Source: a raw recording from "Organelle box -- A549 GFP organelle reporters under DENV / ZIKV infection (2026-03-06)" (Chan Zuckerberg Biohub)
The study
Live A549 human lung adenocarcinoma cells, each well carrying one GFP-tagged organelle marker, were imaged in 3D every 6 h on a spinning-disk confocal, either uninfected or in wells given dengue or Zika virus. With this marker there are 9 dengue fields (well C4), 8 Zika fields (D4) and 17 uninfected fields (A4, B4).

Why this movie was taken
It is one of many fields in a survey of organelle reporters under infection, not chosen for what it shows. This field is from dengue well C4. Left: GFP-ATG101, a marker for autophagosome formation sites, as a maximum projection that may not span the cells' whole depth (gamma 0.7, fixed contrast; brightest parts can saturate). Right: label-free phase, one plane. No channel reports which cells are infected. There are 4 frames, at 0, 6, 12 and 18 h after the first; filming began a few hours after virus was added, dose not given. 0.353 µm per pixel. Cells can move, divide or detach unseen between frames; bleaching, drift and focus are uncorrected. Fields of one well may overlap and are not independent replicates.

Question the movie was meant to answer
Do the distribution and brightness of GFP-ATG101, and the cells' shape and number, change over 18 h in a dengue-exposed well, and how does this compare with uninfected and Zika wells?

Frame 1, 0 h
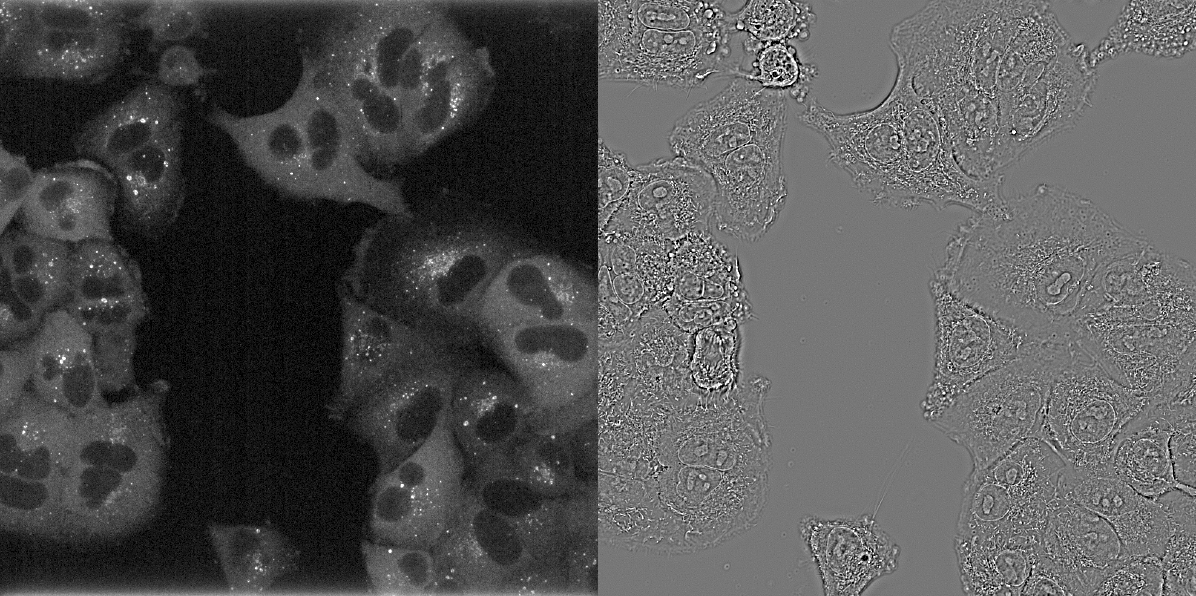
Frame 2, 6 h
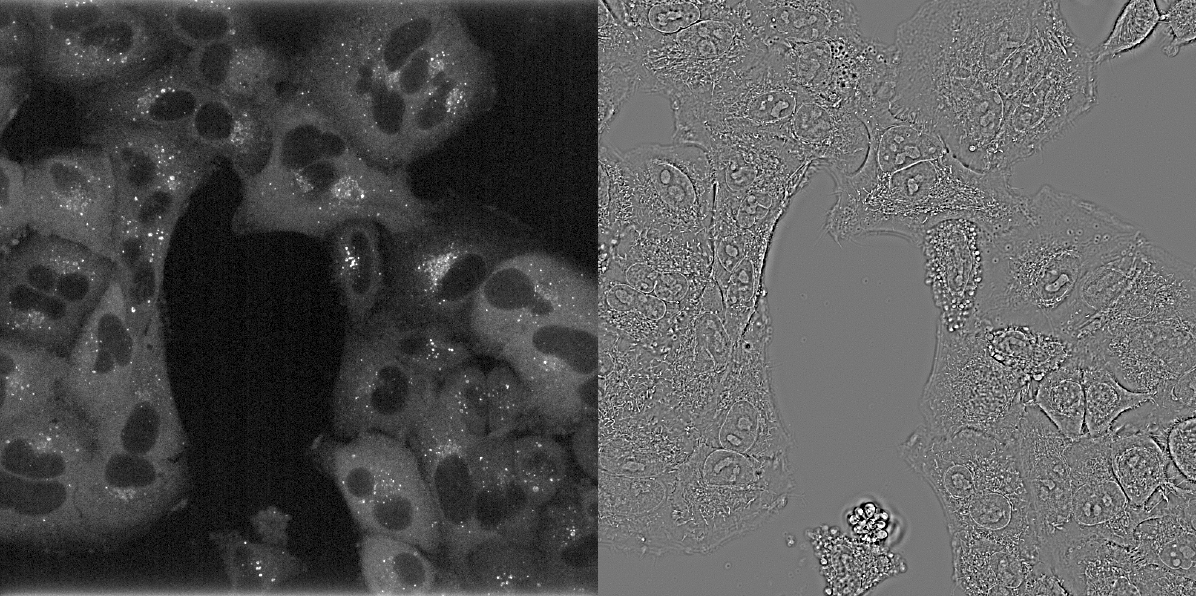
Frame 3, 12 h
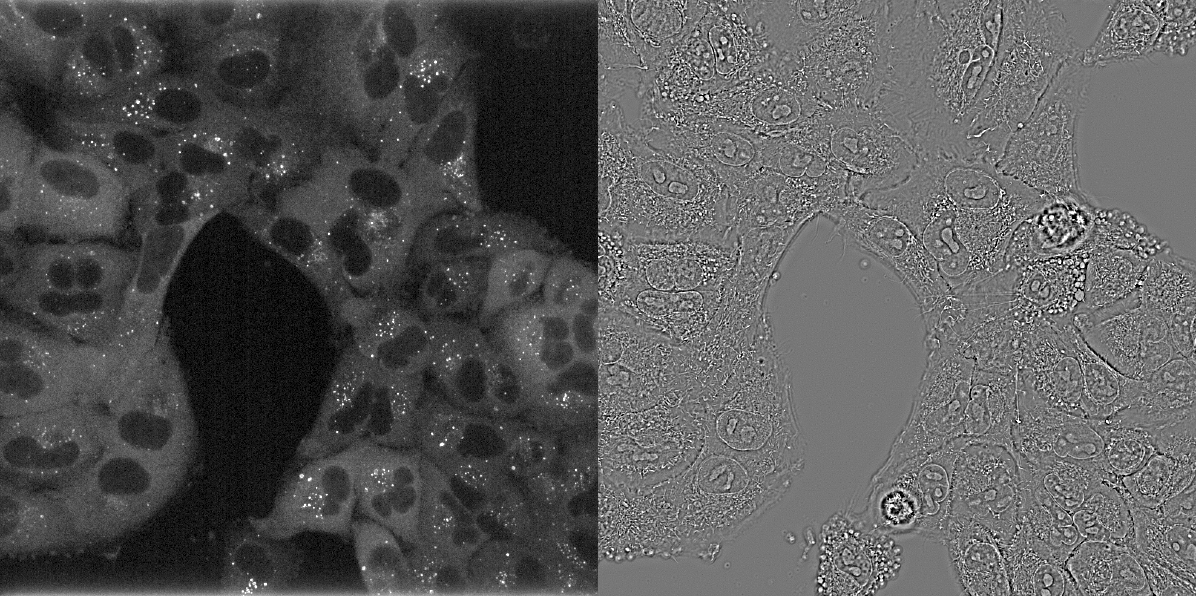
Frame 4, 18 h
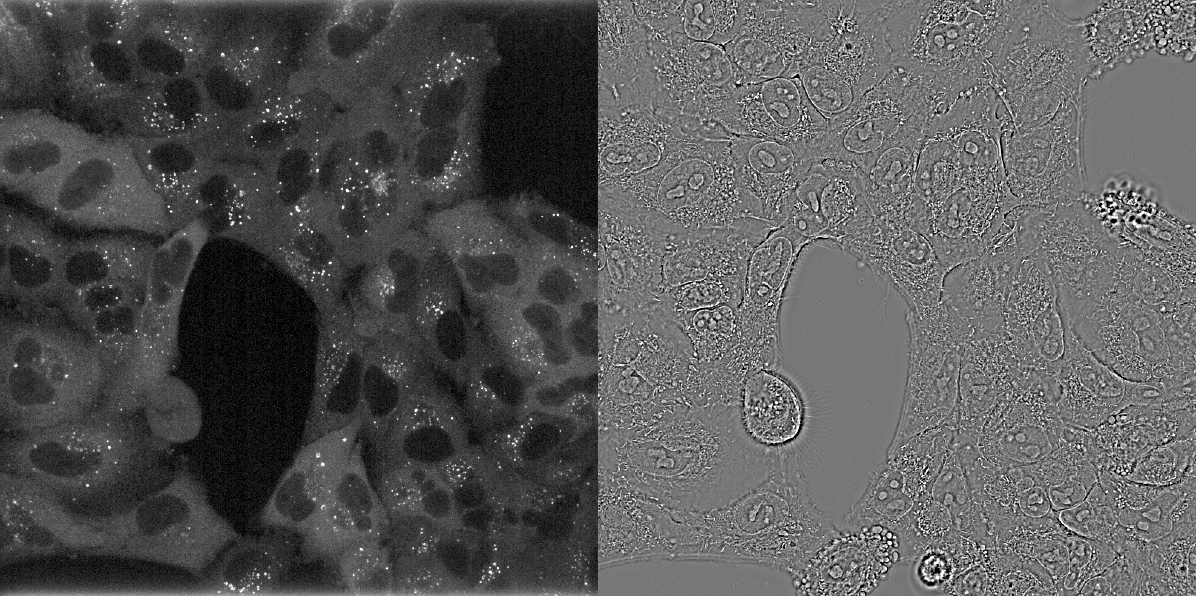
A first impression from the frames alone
GFP-ATG101 shifts toward fewer-class, brighter puncta: bright spots increase while faint spots and the cytosolic pool do not. Frames: discrete, well-separated bright perinuclear puncta become commoner from 6 to 18 h. The earlier measurements give about +34% for bright puncta per cell area, with faint puncta and median cytosolic brightness flat. Two Zika fields and a second dengue field also rose, while two uninfected fields did not rise clearly. Established: ATG101 works in the ULK1-FIP200-ATG13 complex that starts phagophores. Inference: this pattern fits more complex recruited per site, or longer dwell or coalescence of sites, better than a general burst of new small sites. A stall in initiation or accumulation on late vesicles is as possible as more autophagy. Focus and the small number of fields limit confidence.

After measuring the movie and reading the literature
Bright ATG101 spots rise without virus too
In this dengue-exposed field the bright spots of an autophagy-start protein become more common over 18 hours, but one of three virus-free fields shows a similar rise, the second dengue field does not, and sharper late images explain part of it.

The claim that would matter, that dengue gathers more ATG101 at each site, did not pass its main test. Two of three virus-exposed fields show a clear rise in bright spots, but so does one of three uninfected fields, and the second dengue field does not. A field-level permutation test does not separate the groups on any of five measures (p 0.2-0.5). With so few fields that test is weak. Counting every field, replicate wells and staining for infection would be needed and could not be done here.

What is seen: ATG101 belongs to the complex that starts autophagosomes (established), and its bright spots in the main field go from 3.3 to 5.4 per 1000 µm² of cell over 18 h, with flat cytosol (1.68-fold, 1.14-2.44 by tile bootstrap). The finer claim, bright up and faint unchanged, depends on the cut: mid-strength spots rise 39%, and the faint class is partly background. The rise is clearest on the right, uneven above and unsteady on the left.

Uninfected2_5 shows the same pattern: bright spots 1.64-fold up, flat cytosol, faint spots down. At 18 h the highest density of all is in that field. The main and Zika fields began lowest, which enlarges their ratios.

Could imaging have made it? In part. A maximum projection that may miss part of the cell gains spots when cells flatten or focus improves, and late spots are narrower. Matching sharpness lowers the main rise from 1.65 to 1.48 or 1.35, depending on the match. Clipping doubles, so peak brightness per site cannot be compared.

Evidence against my reading: every measure leans toward the exposed fields, by 1.2-1.4-fold raw and 1.3-1.5-fold after matching; Zika does not shrink with matching (2.00); and spots above twice local cytosol rise 2.1-fold in the main and Zika fields against 0.91-1.45 uninfected. I therefore put 20% on a modest virus effect, 70% on ordinary culture change and field variation with some focus help, and 10% on focus or flattening alone. The cause is untested: infected cells cannot be identified, and 6 h steps cannot show dwell time, coalescence or flux.

The record has no counts and no paper. The nearest paper opened, PMC12713146, followed LC3 in Zika-exposed Huh7 cells, found vesicle number not significantly changed, and used uninfected controls because baseline autophagy can change with time plated. Nothing beyond a different marker, cell and virus is left as new.

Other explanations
1. Virus exposure adds to ATG101 gathering at sites (about 20%). For: 2 of 3 exposed fields rise strongly; all five measures lean this way. Against: dengue_5 flat; uninfected2_5 rises; end levels overlap; p 0.2-0.5; one well per virus, no infection marker.
2. Focus or flattening alone (about 10% as sole cause; a likely contributor). For: second-moment spot width is lower at 18 h in 5 of 6 fields; matching lowers the main rise. Against: x1.35-1.48 remains; Zika_3 does not shrink (x2.00 matched); phase sharpness is steady in the main field.
3. Different cells entering the frame (contributor). For: cell area grows from 23.7 to 32.8 thousand µm². Against: the rise is present in all three cytosol-brightness classes (25-35: 2.1 to 4.9; 35-60: 6.0 to 9.3).
4. Coalescence of small sites. Against: mid spots rise too; nearest-neighbour spacing is unchanged (3.0 to 2.8 µm). Not testable at 6 h steps.

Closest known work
PMC12713146 (opened, passages read): nearest known. Same: live autophagy-spot imaging in Zika-exposed cells with uninfected controls. Different: mKate2-LC3 in Huh7 cells, fluorescent virus separating infected from bystander cells, hourly for 36 h, no dengue. It reports that vesicle number was not significantly variable at 1, 18 and 36 h (infected median higher, bystander lower), and says uninfected controls guard against baseline autophagy changing with time plated. Left as new: only the marker (ATG101), A549 cells and dengue, with no infection effect established.
Not opened, search text only: PMC3848819 (dengue induces autophagy); PMC6801812 (TIM-1 and dengue autophagy); PMC6063886 (autophagy compromised in contact-inhibited cells, a check, opposite in direction to a density-driven rise). No paper on ATG101 spots in dengue or Zika infection turned up.

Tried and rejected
Seven brightness cuts, regions, cytosol classes, relative and summed contrast, tile bootstrap, injected spots, blur matching and a field permutation test. A first fixed-blur test did not change the measured width; four width fits failed; both were replaced by bounded fits for all frames. Matching weakened my earlier focus argument: the main rise drops only to x1.48 there, and the exposed-uninfected gap does not shrink, so I lowered my confidence in the ordinary explanation. Not run: all 34 fields, well-level replication, infection staining, minute-scale imaging. The five-movie limit was used; three other decoded folders seen on disk were not read. 'Not real' in the novelty field means no infection-linked effect was shown; the rise in this field is in the pixels.

